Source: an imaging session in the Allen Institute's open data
# Slow waves return to a patch of motor cortex as a mouse loses control of one neuron

This mouse could earn water by activating a single neuron in its motor cortex. Mice usually get better at that within minutes. This one started almost perfectly and got worse, succeeding on 29 of the first 32 trials, 21 of the next 32 and 14 of the last 32.

The surrounding cortex changed too. At rest, the whole sampled patch pulsed together about once every 1.6 seconds. The rhythm faded when the task began, then grew back until the quiet stretches that held it filled nearly half the time. The neuron that controlled the water was most active in brief bouts of shared activity. One of its neighbours did the opposite, firing on the crests of the slow waves and falling nearly silent around reward. Control was lost as the network slid back towards its resting state, although the waves themselves did not seem to block it.

## The circuit and the experiment

Layer 2/3 of motor cortex is a recurrent network of excitatory neurons and local inhibitory cells. It combines input from sensory cortex, frontal cortex and thalamus, and passes the result to the deeper neurons that project towards the muscles. Other work shows that such networks change with the animal's state. In a still or sleeping mouse, the voltages of neighbouring cells swing slowly and together. During active behaviour the swings shrink and the cells sit at a steadier, depolarised level (see Pala and Petersen, 2018, eLife).

Here 23 excitatory cells, picked by the experimenter, were imaged 125 micrometres deep in the primary motor cortex of a head-fixed female mouse nearly six months old. They carried the slow calcium indicator GCaMP6s and were sampled about 19 times a second. Activity is given as the percentage rise in fluorescence above baseline. Each signal includes some light from the neuropil, the mesh of axons and dendrites around the cell body.

One cell, the conditioned neuron, drove a water spout. Once the cell had been quiet for half a second, a trial could start: the spout withdrew and a tone sounded. The spout stepped closer whenever the cell was more than about 70% above baseline, and faster the brighter it became. Nine steps within ten seconds brought it within reach, and a lick then released water. The rule stayed fixed for 96 trials over 22 minutes, and the median success took 3.2 seconds. The cells were also recorded at rest, for about four minutes before the task and in two six-minute blocks afterwards, which apparently included flashes of light.

In the published version of this task, the conditioned neuron roughly doubles its activity over the first 40 trials, the only ones analysed, while most neighbours change little (Daie and colleagues, 2026, bioRxiv preprint). The measurements below all come from this one session. Its place in the mouse's training is unknown.

## Bouts and waves

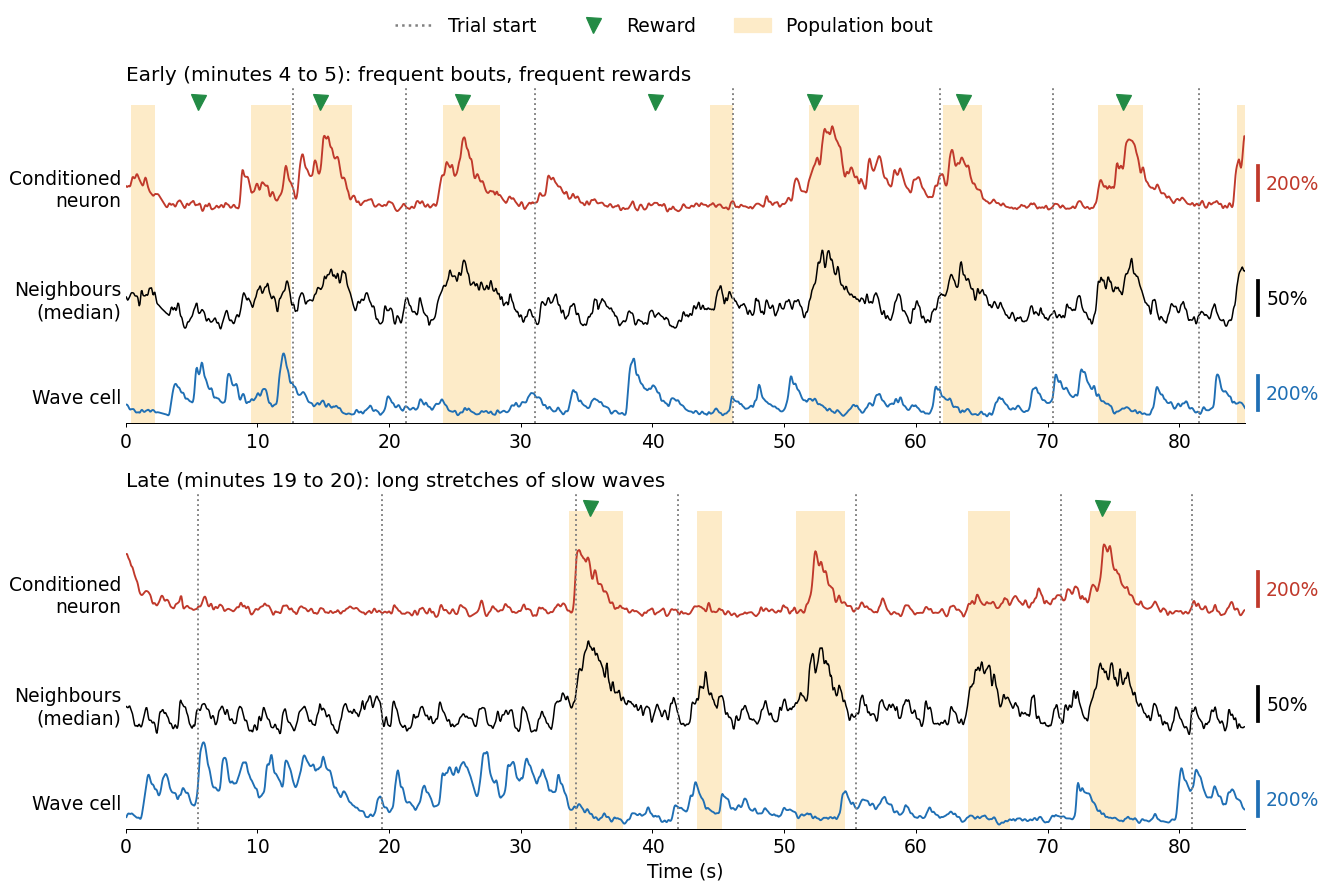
**1. The conditioned neuron mostly earned water during bouts shared with its neighbours.** The figure shows 85 seconds from early in the task and 85 from near the end. The shaded periods are bouts, when the neighbours' average stayed more than 50% above baseline for over a second. There were 111 bouts, typically 2.9 seconds long. They filled 26% of the task, yet held 48 of the 64 spout arrivals, where chance would give 16.

In the second before reward, 19 of the 22 neighbours were reliably more active than usual. Much of that may be shared neuropil light. With five weakly active cells as a stand-in for neuropil, four to eight of the other 17 still rose, depending on how much was subtracted. The conditioned neuron reached half its peak 0.8 seconds before reward and the typical neighbour 0.7 seconds before, so neither clearly led.

Drinking does not account for this. The neighbours rose by 25 percentage points during 19 bursts of the conditioned neuron that brought no water, against 33 points during 46 rewarded bursts.

The coupling was loose, however. In 29 bouts the conditioned neuron stayed below 100%, and 35 of its 90 large bursts peaked outside any bout. All the neighbours together predicted only 30% of its variance.

The cell probably receives a broad drive that accompanies arousal or movement, plus a more private input that decides whether it bursts. The brain shifted slightly more during bouts than during quiet, about 0.7 against 0.5 micrometres, which hints that the mouse was moving its body.

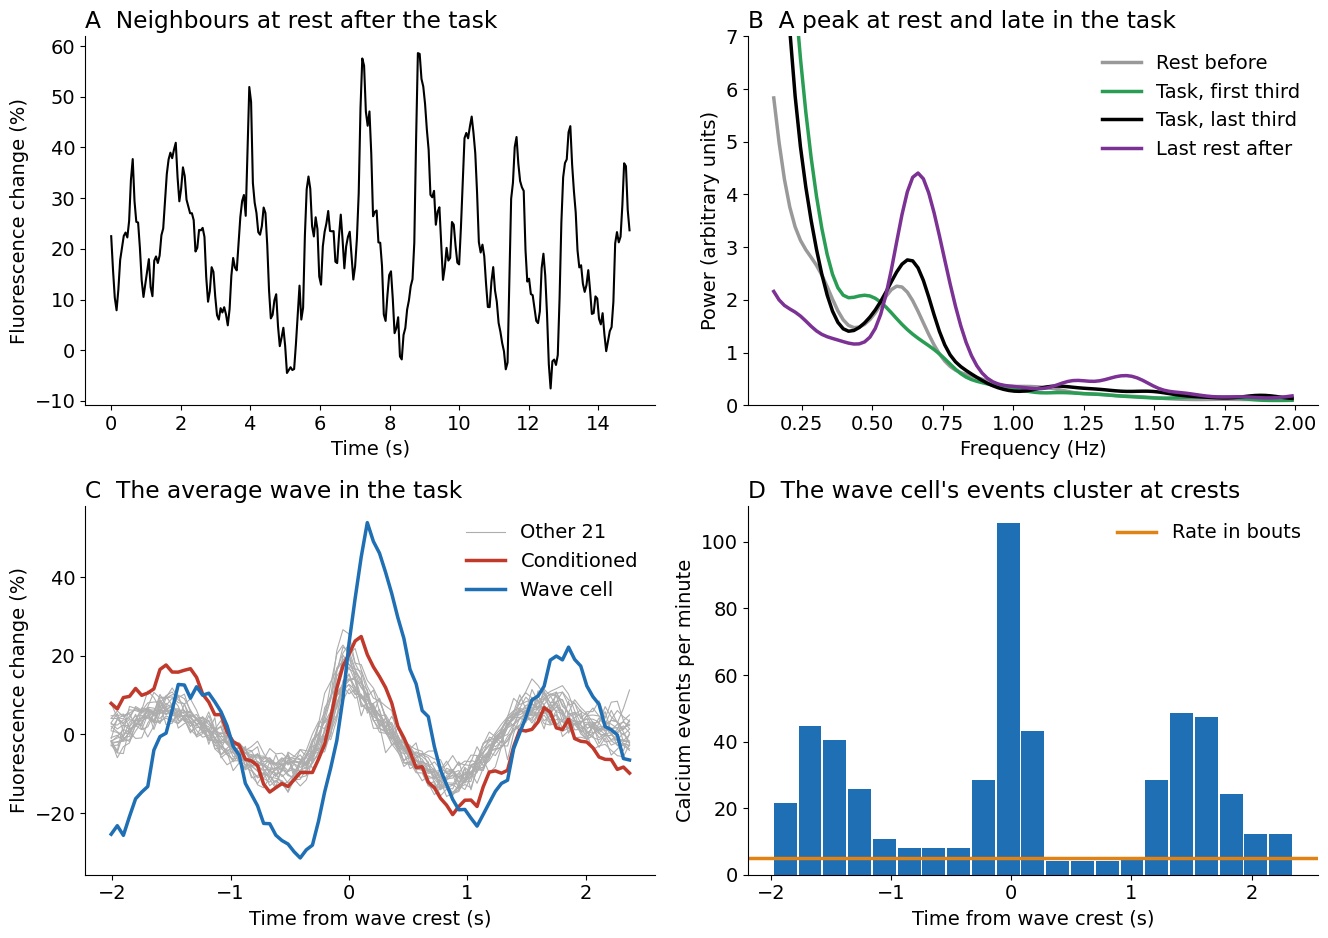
**2. Between bouts, the whole patch oscillated at 0.6 to 0.7 Hz.** Quiet stretches, meaning at least six seconds of low average activity, were filled with waves. During the task a typical wave rose 26% from its trough and lasted a little over half a second. The median interval was 1.6 seconds, and half of all intervals lay between 1.4 and 1.9 seconds. Waves rose faster than they fell (panel A).

The rhythm was already present at rest before the task, at 0.61 Hz, so the task did not create it. It was weak and irregular in the first third of the task and clear again by the last, at about 0.63 Hz. It was strongest in the final rest, at 0.68 Hz (panel B).

Every cell's signal carried the rhythm, with a median correlation of 0.71 to the rest of the group. Twenty-one cells rose and fell within 0.05 seconds of the common wave and with nearly identical shapes (panel C). That uniformity suggests that most of the signal is the pooled activity of local axons and dendrites, rather than every cell body firing on every cycle.

Brain movement is an unlikely source. Displacement, measured about once a second, correlated with the wave by less than 0.1. A heartbeat beating against the imaging rate could also mimic a slow rhythm, but neither artefact explains the firing described in the next finding.

The rhythm resembles the cortical slow oscillation of sleep and anaesthesia, in which recurrent excitation ignites a shared active phase, and adaptation and inhibition end it. Head-fixed mice do often fall asleep during imaging (Turner and colleagues, 2020, eLife), but nothing here measures sleep.

There is a second possibility. Related transgenic lines, including one with this same indicator gene, can produce brief epileptiform discharges, typically at 0.1 to 0.5 Hz (Steinmetz and colleagues, 2017, eNeuro). The waves here were only a little faster, and it would take an electrical recording to tell the two apart.

**3. One neuron fired on the waves and was quiet in the bouts.** This "wave cell" was the only cell negatively correlated with all 22 others. It produced large calcium events of its own, which remained after the shared signal was subtracted. They came 24 times a minute in quiet stretches, 5 or 6 times a minute in bouts and 3 times a minute around reward. The conditioned neuron had the reverse preference, with 11 events a minute in quiet and 23 in bouts.

The wave cell fired on 57% of waves, just as they crested (panel D). A window around the crests covering 39% of quiet time held 79% of its events. Its fluorescence peaked about 0.2 seconds after the common wave, as expected of calcium accumulating in a cell body. Its opposition to the population was already there before the task (correlation −0.43, against −0.38 during it), so conditioning did not produce it. In the two rests afterwards it was weaker, at −0.14 and −0.24.

Bouts raised the surrounding signal more than waves did, yet this cell fired less in them. It may need a sharp, synchronous volley after a pause, and be held down by the sustained inhibition of a bout. That is a guess, but it has a precedent: in whisker motor cortex, more than half of layer 2/3 neurons are suppressed during whisking (Sreenivasan and colleagues, 2016, Neuron). A hand-picked sample cannot say how common such cells are here.

The rhythm even reached the spout, perhaps partly through neuropil light. Failed trials still gained a median of three steps, and 69% of those steps fell in the half of the cycle around the crest.

## How control was lost

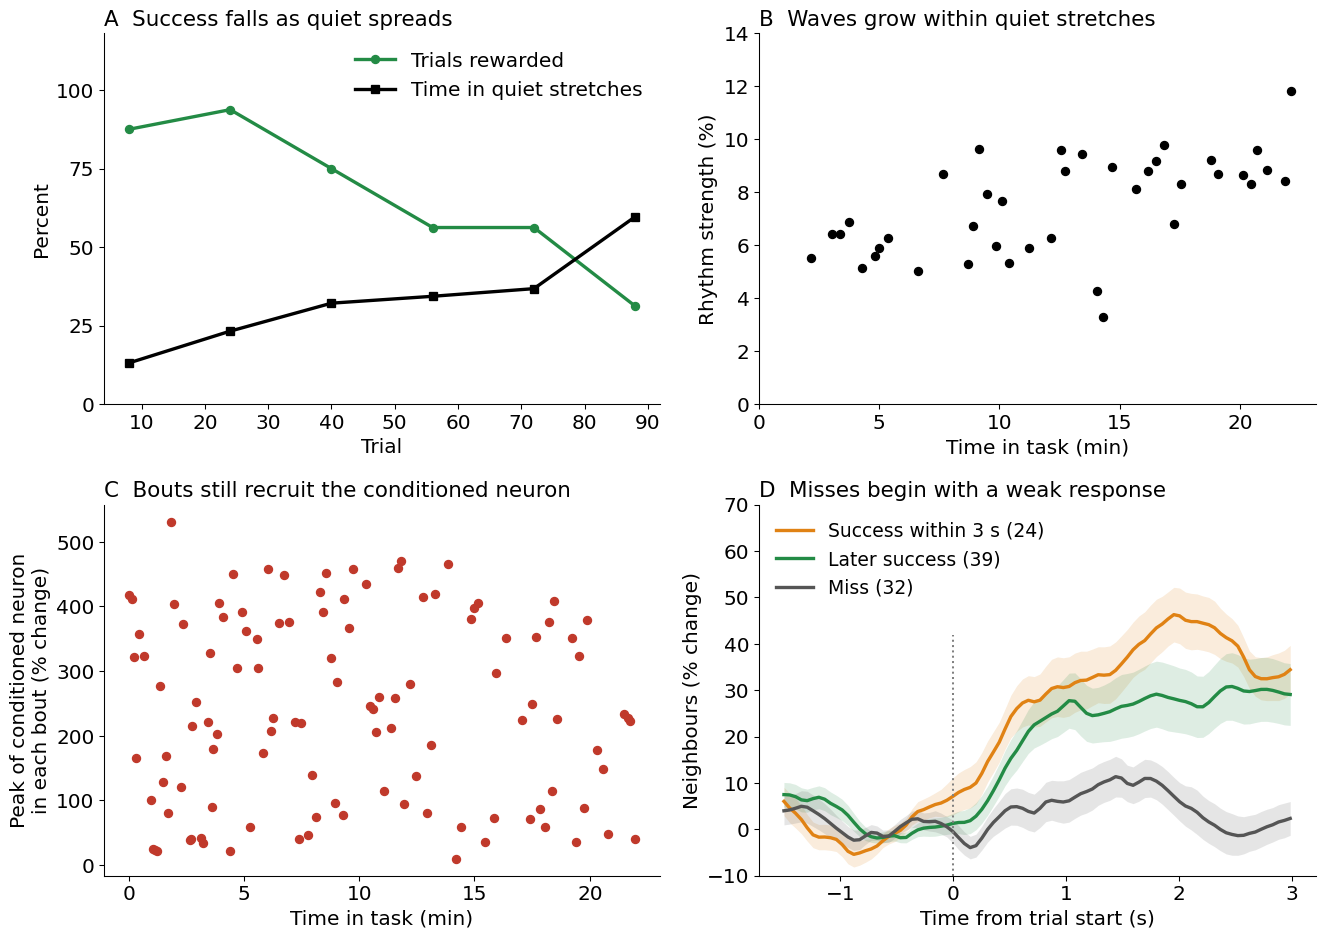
**4. As success fell, the network drifted back towards its resting state.** Across the three thirds of the task, quiet stretches took up 18%, 33% and 48% of the time (panel A). Bouts thinned from 6.5 to 4.8 to 3.8 a minute. Some of this could be a result of failure, since a missed trial brings no drinking. But the quiet itself also changed. The strength of the rhythm within it, its typical swing about the mean, grew from 5.9% to 9.0% (panel B; rank correlation with time 0.59 across 39 stretches). Rest before the task had looked much the same as the end, with quiet filling half the time and a strength of 8.3%.

From the first third to the last, the conditioned neuron's mean activity fell by 38%, the second largest drop of any cell. Most of that loss came in the last third, after success had begun to slip. The wave cell's activity rose by 68%, the largest gain, but on a different schedule. It jumped from 4 to 16 events a minute just over three minutes into the task, while the mouse was still succeeding. The other cells fell by about 15% on average.

The conditioned neuron could still burst. Its median peak within bouts was 227%, 245% and 226% across the thirds (panel C). Its baseline dimmed by only 5%, enough to cost a trial or two at most, and the field drifted by about 2 micrometres. Fewer bouts account for only about a quarter of its lost activity. Most of the loss came between bouts, where its mean level fell from 74% to 44%.

The waves did not appear to suppress it. In a quarter of quiet stretches it averaged more than 100% above baseline. Apart from the trend across the session, its activity in each half minute was unrelated to the strength of the rhythm (correlation −0.03) or to the wave cell (0.09).

Falling arousal could lie behind both the growing waves and the cell's lost drive. Acetylcholine, noradrenaline and thalamic input are known to depolarise cortex and suppress slow waves, and their withdrawal is the natural guess. Satiety may have contributed, but the mouse never stopped accepting water. It collected all 64 rewards, licking a median of 0.1 seconds after the spout arrived, with 10 or 11 licks per reward in every third.

**5. The network's first second foreshadowed a trial's outcome.** Twenty of the 23 signals rose at the start of a trial, beginning within about 0.3 seconds. Over the following second the neighbours rose by 23 percentage points on trials that would succeed and by only 5 on trials that would fail (panel D).

The difference held after allowing for trial number and the previous outcome (p = 0.002), and for successes that took at least three seconds, where the early rise was 21 points. As a forecast it was modest, ranking a success above a failure 71% of the time. The conditioned neuron's own first second scored 85%, and the neighbours added nothing reliable to it. By then the spout had averaged three steps on successes and under one on failures, so the neighbours may partly have been responding to its approach.

The moments before the trial said less. Neither the neighbours' level nor the strength of the rhythm predicted the outcome, although the conditioned neuron was more active before successes, 39% against 19%. The neighbours' response to trial start shrank only slightly and unreliably over the session, from 19 to 15 points. These results count against a simple picture in which large waves block the cue.

The tone and the retreating spout probably act as a rousing signal that only sometimes catches. Failed trials were not simply blank: in 20 of the 32, a bout began but did not bring the spout home in time.

**6. The conditioned neuron did better than its resting activity would have, with no sign of a lasting gain.** Replaying its activity through the spout's rule reproduced 92 of the 96 real outcomes, so the same replay can estimate what other activity would have earned. Rest before the task would have succeeded on 28% of trials, and the two rests afterwards on 30% and 28%. These short rests could hide a modest change.

In the first third of the task, the replay succeeded on 84% of trials begun at the true times and on 70% begun at arbitrary moments when the cell had been quiet. In the last third the figures were 47% and 44%. Most of the early advantage over rest therefore came from the cell being generally more active, and less from its timing relative to the cue.

That advantage was present from the outset, with 14 of the first 16 trials rewarded. It looks more like the effect of being engaged, or of a strategy carried over from earlier days, than like new learning about this cell.

## Inside a rewarded bout

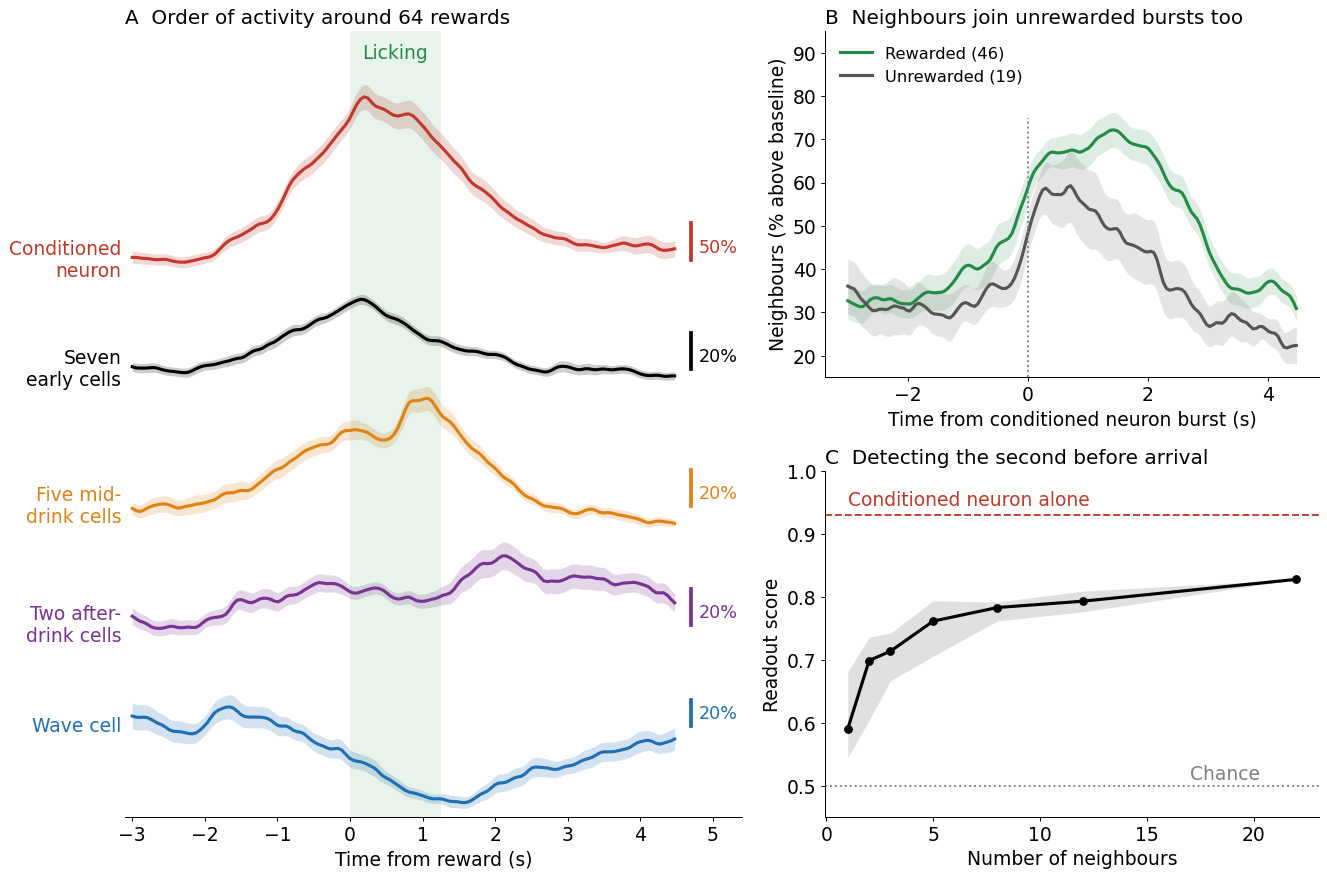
**7. On average, cells peaked in a loose order over about two seconds.** The conditioned neuron and an early group peaked around 0.2 seconds after reward (panel A). Several of these early signals were weak and may be mostly neuropil. Five cells had a second, larger peak on some trials at 0.9 to 1.1 seconds, late in a run of licks that typically lasted 1.25 seconds.

Two further cells rose once licking had ended, on about six rewards in ten. They gained an average of 23 and 29 percentage points after the last lick, when most cells were fading, and peaked about 2.1 seconds after reward. The wave cell reached its minimum around the end of licking and recovered over the next three seconds.

The groups were chosen by inspection, and the order of peaks agreed moderately between random halves of the trials (rank correlation about 0.5). The first part of the bout appeared with or without water, but rewarded bouts lasted longer (panel B). The later groups probably follow stages of consumption, such as licking, swallowing and settling the jaw. Nothing here shows that they signal the value of the reward or that one group drives the next.

**8. A handful of neighbours carried most of what the group revealed about approaching success.** The neighbours' activity could distinguish the last second before spout arrival from other seconds within trials (panel C). On held-out trials, with 0.5 as chance and 1 as perfect, one randomly chosen neighbour typically scored 0.59. Two scored 0.70, five 0.76 and all 22 together 0.83. The conditioned neuron alone scored 0.93, as expected of the cell that moved the spout.

The neighbours' plain average already reached 0.77. Their information was therefore largely redundant, and mostly amounted to the news that a bout was under way. This is what a common input would produce, helped by shared neuropil light.

## What the session adds up to

In this patch of motor cortex, one neuron favoured active bouts and another favoured slow waves, and both preferences were there before the task began. Water happened to depend on the first. Early in the task the network left its resting rhythm. As the rhythm returned, the rewarded cell faded and the wave cell grew, each on its own schedule.

That the mouse grew drowsy or disengaged is the most economical interpretation, but it remains an inference, because no pupil, body movement or electrical recording was available. The protocol, designed for optogenetic stimulation, also reserved about 2.5 seconds after each trial for blue light, and the mouse had received injections whose contents are not recorded. Some equipment began responding in that period from the eighteenth trial, but whether light reached the animal is unknown. The mouse succeeded on 15 of the next 16 trials, and both the rhythm and the wave cell's jump came earlier, so light is not an obvious cause. A slow effect cannot be excluded, and light pulses given between the last two rests may have affected the final one.

The arousal idea makes a testable prediction. Rousing the mouse late in such a session should shrink the waves, quieten the wave cell and restore control of the spout at once, with no further training.

